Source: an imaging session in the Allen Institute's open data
# A motor cortex neuron that earned water with no clear sign of learning, and peaked when the mouse drank

For fourteen minutes, one neuron in the motor cortex of a mouse controlled a water spout. It brought the spout within reach on 58 of 68 trials, and its activity climbed handsomely before the average reward. This looks like a mouse that has learned to command a single cell.

It probably is not. A simulated neuron that knows nothing of the task wins as often and climbs at least as high. What sets the real neuron apart comes a moment too late to be useful: it jumps as the tongue meets the spout and stays active while the mouse drinks. Two loosely coupled partners rise with it. The session shows what this patch of cortex does when reward is attached to one of its cells but little change is demanded.

## The circuit and the task

Layer 2/3 of primary motor cortex is a recurrent network of excitatory pyramidal cells, held in check by local inhibition. It combines sensory, thalamic and frontal input and passes the result to the deeper layers that command movement. Tying reward to one of its cells, the conditioned neuron, asks whether the brain can find that cell and drive it on demand.

Often it can. Across 78 sessions of this task in ten mice, performance improved within tens of trials, and the conditioned neuron's activity roughly doubled by trial 40 while most neighbours changed little (Daie and colleagues, 2026, bioRxiv preprint, PMC12991118).

Here the mouse was a female of nearly five months, head-fixed in a tube, with the calcium indicator GCaMP6s in her excitatory neurons. Twelve hand-picked cells, 125 µm deep in a field 0.8 mm across, were followed about 19 times a second through 54 seconds of rest and then the task. Activity is given as a percentage above each cell's own running baseline fluorescence, and changes as points on that scale. It mostly reflects bursts, since imaging of this kind misses many single spikes (Huang and colleagues, 2021, eLife, PMC8060029). Seven cells produced large, distinct events and two were weakly active. Three were nearly silent, and their average serves as a gauge of the background glow from surrounding axons and dendrites.

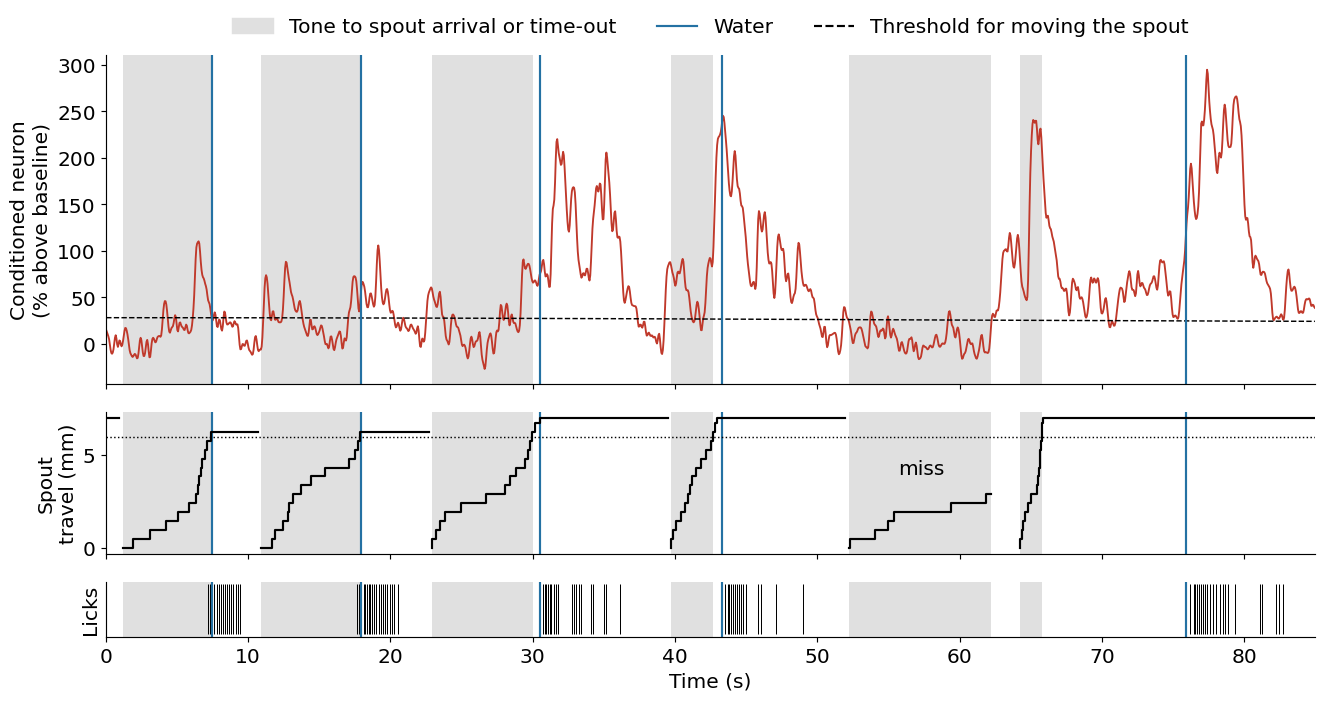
The figure shows six consecutive trials. After a tone, the spout stepped towards the mouth whenever the conditioned neuron was brighter than a fixed threshold, and faster the brighter it was. It had ten seconds to travel 6 mm (dotted line). A lick then released water. The next trial began about two seconds after a miss or, following water, two seconds after the neuron had fallen quiet again.

The neuron really was in control. Spout speed followed it closely (correlation 0.79, against at most 0.31 for any other cell), and its activity alone reproduces the outcome of virtually every trial. The spout lagged by about 0.3 s. That lag, and all timings of cells against behaviour, carry one uncertainty: the cells may have been active 0.3 s earlier than stated. Timings between cells are unaffected.

## The neuron won no more often than a cell blind to the task

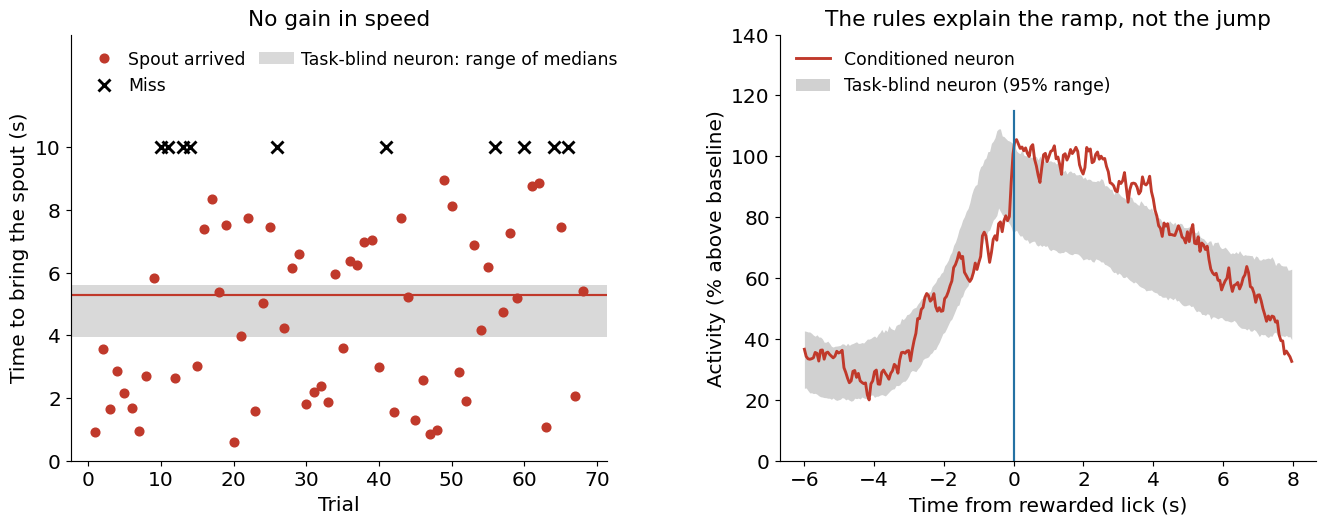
The threshold was generous. During rest, with no spout to move, the neuron was already above it 82% of the time, against 62% during the task. That resting activity would have won a trial from any starting moment, typically in about two seconds.

One yardstick is a task-blind neuron: a simulated cell with the same range of brightness and the same tempo of fluctuation, playing by the same rules, but deaf to tone and reward. It tests whether the real activity was well timed. Such cells succeeded on 91% of trials (95% range, 84 to 96%) and took a median of 4.7 s (4.0 to 5.6 s), counting misses as ten seconds. The real neuron succeeded on 85% and took 5.3 s, the red line in the left panel.

Practice brought no net gain. The first nine trials took a median of 2.2 s and the other 59 took 6.2 s. Performance recovered from a cluster of misses in trials 10 to 14, but not to its opening level. The neuron's activity between tone and spout arrival did not grow across the session (rank correlation 0.02). Its average level was 60% above baseline both at rest and during the task, while the baseline itself was falling.

Even the climb before reward needs no intention. Water comes only after the cell has been active, so looking backwards from water always reveals a rise. In the last second before reward the task-blind cells averaged 90% above baseline, and the real neuron only 76% (right panel).

One measure leans the other way, and it is one in which Daie and colleagues saw learning. Activity in that last second rose from 64% in the first third of rewards to 87% in the last third, a borderline trend (p = 0.06). But the cell was also dimming, and so needed more activity to move the spout equally far. Task-blind cells with the same dimming gained as much in a quarter of simulated sessions.

The probable explanation is that there was little to learn from. Ordinary fluctuations already paid on most trials, so a new strategy offered little gain. The session was also short, and the mouse's earlier training is unknown. None of this shows that she could not have learned.

## The tone evoked no prompt response

The conditioned neuron changed by −2 points in the second after the tone, with a margin of about 7 points either way. None of the other eleven cells responded detectably in the first two seconds either, although many motor cortex cells do.

For the conditioned neuron this may be by design, since experimenters in this task prefer cells with weak responses to the tone. Nor does it count against learning. In the mice of Daie and colleagues, conditioned neurons gained activity late in the trial and changed little early on.

## The neuron jumped with the lick

At the rewarded lick, the real neuron parted from its task-blind imitations. It rose by 31 points between the preceding second and the following half second, while they typically fell by 3. None of 500 simulated sessions matched the jump. Over the next three seconds the neuron averaged 99% above baseline, at the top of the simulated range (typically 81%).

The jump was half complete about 0.1 s before the tongue made contact. It therefore began before the water flowed and cannot have started as a response to taste. It also followed the mouse's action more closely than the spout's arrival. The mouse licked a median of 0.4 s after arrival, sometimes many seconds later. In matching brief windows, the neuron rose by 26 points at the lick and by only 4 at arrival. The last trial in the first figure shows the distinction: the spout waits ten seconds, and the neuron surges again when the mouse finally drinks.

The response was a tendency, with a rise on 37 of 56 rewards (the first trial, which had no lead-in, is left out). Whether any lick would do is unresolved. When the mouse resumed licking after a pause, with no new water, the neuron rose by 11 points, too variably to be told from either zero or the rewarded response. Its activity while she drank bore no clear relation to how many licks she made.

Background light explains at most part of the jump. The background rose by 4 points at the lick, and 20 of the neuron's 31 points remained after allowing for their shared fluctuations. Brain motion may contribute too. The jump was smaller early on (24 points, not significant alone) than after 7.5 minutes (41 points), when the brain was moving more in depth. In the five minutes that followed, motion tracked about 15% of the neuron's variance. Allowing for it left a jump of 23 points overall, although motion was sampled only about once a second, too slowly to catch single licks.

The likeliest source is input related to starting to drink, which could include jaw, forelimb or postural movement and the arousal that goes with them. Movement signals are widespread in the mouse brain and strong in motor regions (Wang and colleagues, 2025, Nature Neuroscience, PMC12779545).

Some 63% of the neuron's above-threshold signal fell in the period after water, and only 18% while it could still win the trial. Waiting for it to fall quiet took up 23% of the session. That waste comes from the rules and the cell's slow fluctuations, and needs no drinking response: task-blind cells gave almost the same figures (62%, 20% and 23%).

## Drinking recruited some neighbours in order and quieted others

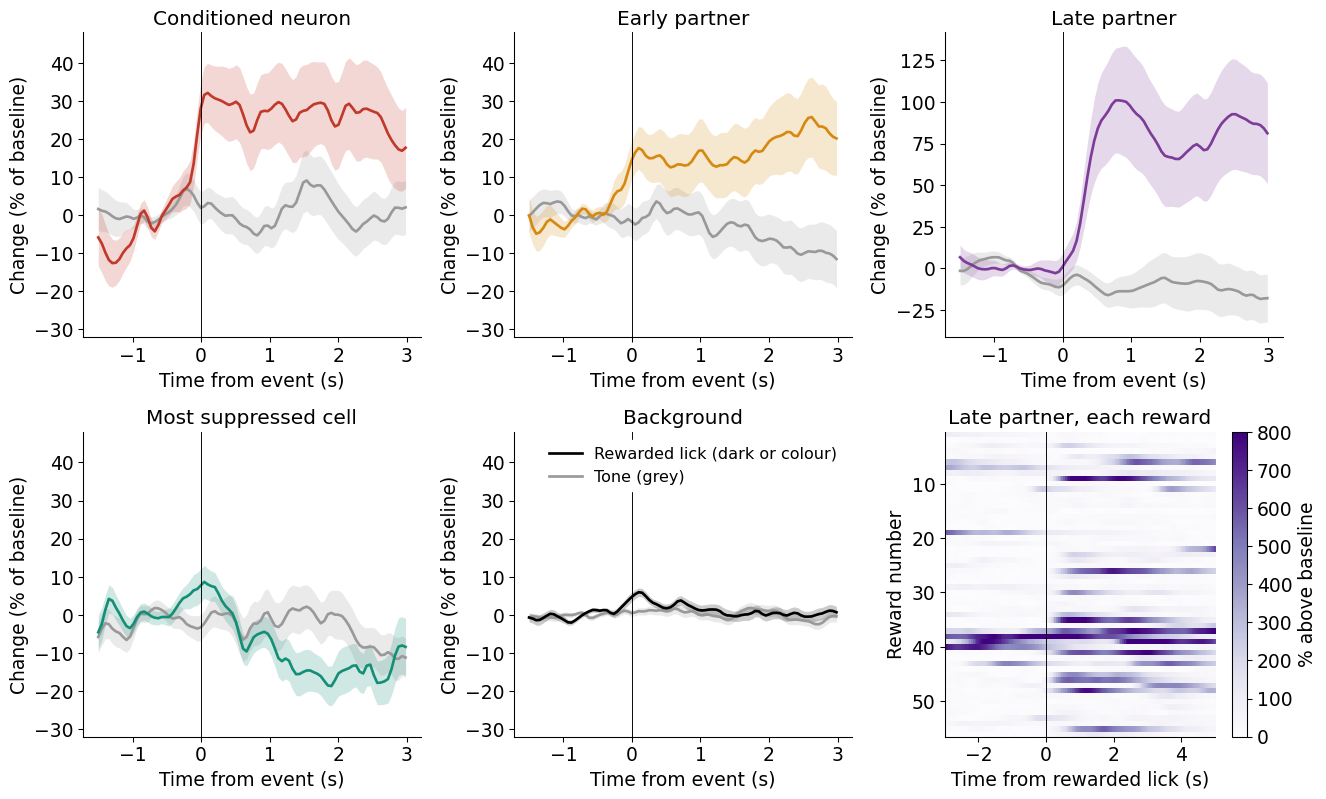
Six of the twelve cells had a reliable time course around the rewarded lick, one of them a nearly silent cell that may only reflect the background. Two more showed a brief rise. In the figure, grey curves follow the tone instead, and shading shows standard errors.

First came the conditioned neuron and an early partner, which rose by 16 points at the same moment. A late partner reached half its rise 0.43 s after the conditioned neuron (95% range, 0.36 to 0.55 s). Its average response was the largest, about 90 points, but that average describes hardly any single trial. On most rewards it did next to nothing. On 14 of 56 it leapt by more than 100 points, sometimes to about nine times its baseline brightness. Such leaps followed 25% of rewards but only 6% of randomly chosen moments. Resumed licking without new water produced no average rise.

What selected those rewards is unclear. The three that the mouse left waiting longest, 8 to 13 seconds, were all followed by large bursts. Overall, however, the link with delay was unconvincing (5 of 10 rewards left for over a second, against 9 of 46 prompt ones; p = 0.10). A cell resting far below its firing threshold would behave this way, bursting only when drinking coincides with a second input. That the second input is a jolt of arousal is a guess.

Two other cells dipped one to two and a half seconds into drinking, to 10 and 8 points below their session averages. Measured from a brief rise at the lick, the first dropped by 17 points and declined on 43 of 56 rewards. The second dropped by 11 points and rebounded as the licking bout ended. Both declines were already present while the brain was steady. Two further cells dimmed by 3 to 5 points, but only late in the session, so motion may explain those.

Drinking thus redistributed activity within this patch. Local inhibition recruited by the active cells could produce the declines, as could the loss of an input that is present while the mouse waits. The order of the rises does not show that one cell drives the next.

## The neuron followed the whole field, and two partners beyond that

The two partners rose and fell with the conditioned neuron before it controlled anything. Their correlations with it, over half-second intervals, were 0.57 and 0.45 at rest, and 0.35 and 0.33 during the task. But the background tracked it at least as closely, at 0.75 during rest and 0.39 during the task. Much of what these cells shared was a fluctuation of the whole field.

The same goes for the wider pattern. Across all 66 pairs of cells, the resting correlations predicted those in the task (correlation 0.72). With the background allowed for, the match among the nine active cells fell to 0.2, within reach of chance. A minute of rest is too short to reveal a finer arrangement.

During the task, a specific link did remain. With the background allowed for, the two partners kept correlations of 0.24 and 0.25, while the other six active cells lay within 0.04 of zero. The partners also ranked highest at rest (0.18 and 0.22), but not significantly, so the trio's existence before the task is only suggested. The neuron did not pull away from them with practice.

The early partner, which had no say over the spout, averaged 47% above baseline on successes and 13% on the ten misses. It was nearly as low on successes that took over six seconds (19%), so what it shared was chiefly the surges that won trials quickly.

A common input that rises and falls with movement or alertness would account for this, perhaps with extra shared input or mutual connections binding the trio. Still, all eleven neighbours together predicted only 18% of the neuron's variance in held-out stretches of the session.

## The cell's signal faded, and so did the mouse's licking

The threshold never moved, but the baseline beneath it did. Between rest and the final two minutes, the conditioned neuron's baseline fell by 24%. The threshold began 5% above baseline and ended 38% above it.

Only about half of that fall was shared. The other cells lost a median of 12% over the same period, gradually, which points to bleaching or a change in the optics. The conditioned neuron was already down 18% about two minutes into the task, when the others were typically still as bright as at rest. That early drop probably reflects a pause in its own steady firing, and it coincided with four of the ten misses.

The fall was enough to matter. With its resting baseline fully restored, the same activity from the same starting moments would have won all 68 trials, in a median of 3.0 s. Undoing only the shared dimming gives 60 to 66 wins, depending on when dimming is counted from. Optical fading therefore explains some misses, but not all. In neither case did the restored trials become faster over the session.

The mouse changed too. Her licks in the four seconds after water fell from about 16 in the first third of rewards to 12 in the last. She left the spout waiting for more than a second on 2 trials in the first half and 9 in the second, and the last reward was still uncollected when recording stopped 14 seconds later. Waning thirst is the probable cause, and it would have weakened any incentive to improve.

## One cell repeated an event of almost fixed size

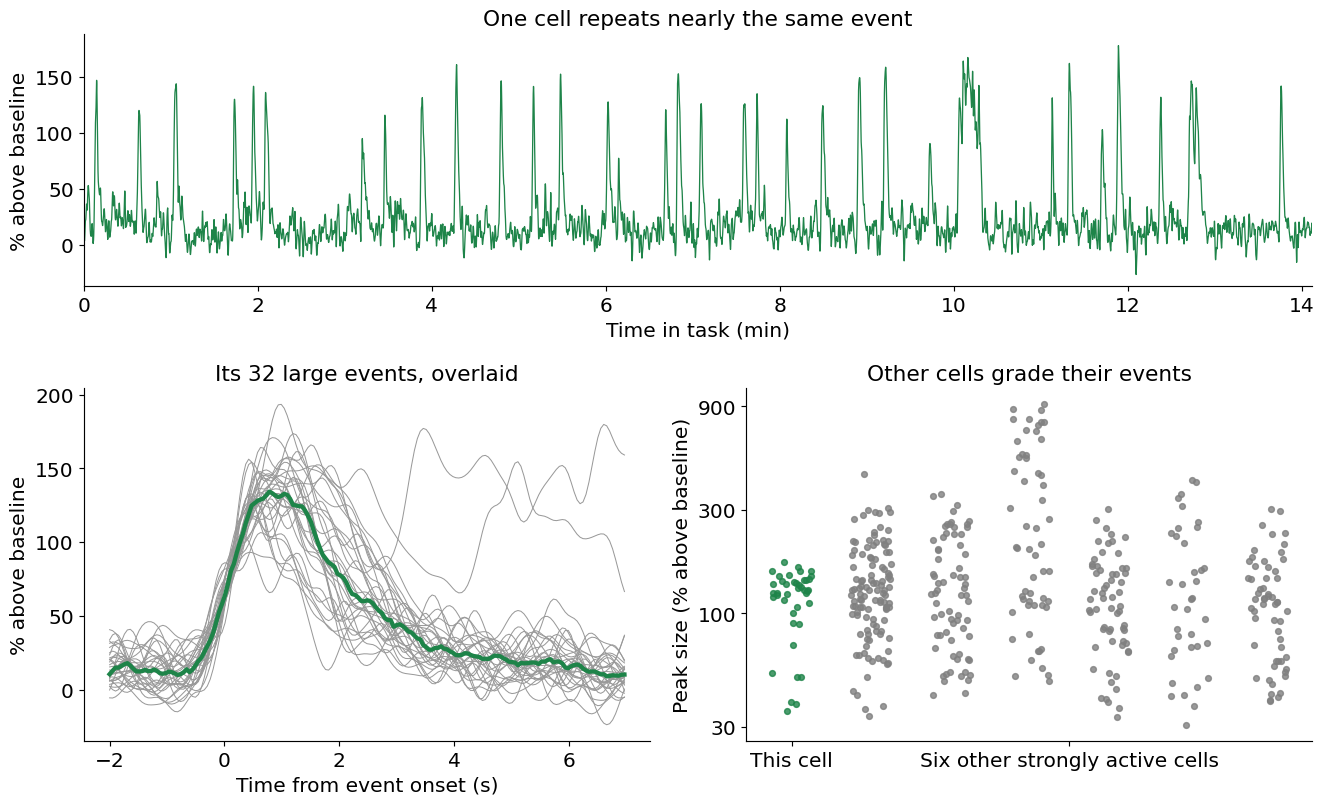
The oddest cell had no response to reward. It produced 32 large events, a median of 24 s apart and never closer than 8 s. They peaked near 145% above baseline and lasted about two seconds at half height. Their size varied by only 14%, against 29 to 68% for large events in the six other strongly active cells. Small events were scarce, and counting them still left this cell the most uniform (31% against at least 50%). Twice it stayed active for many seconds, yet climbed no higher than usual. Both times the background brightened and the image shifted slightly, so the mouse may have been moving.

Similar events occurred at rest, so the task did not create them. The background and the conditioned neuron did not rise with the ordinary events. Nor were they a rhythm, since beyond the minimum gap their spacing was consistent with chance. There was one hint of a tie to the task: 14 of the 32 began two to five seconds after a tone, where about 8 would be expected. That window was noticed after the fact and needs confirming.

A fixed size followed by a pause suggests a regenerative event, such as a burst that runs to completion once triggered. Layer 2/3 pyramidal cells in slices of rat prefrontal cortex can generate sustained plateau potentials under cholinergic modulation (Hagger-Vaughan and colleagues, 2024, PLoS One, PMC11630621). Whether this cell does so is a guess. Saturation of the indicator in a strongly bursting cell could impose a similar ceiling.

Another vigorous cell produced about 20 large events with no detectable relation to tone or reward. Neither body movement nor pupil size was available here.

## What the session adds

These are twelve chosen cells in one mouse, so the proportions do not describe the layer as a whole. Riding on a field-wide fluctuation were a loosely coupled trio that rose with drinking, cells that dipped as it rose, and cells occupied with something else. Under an easy threshold, the neuron's ordinary fluctuations were enough to keep the water coming. Its clearest link to behaviour was with collecting the reward it had already earned.

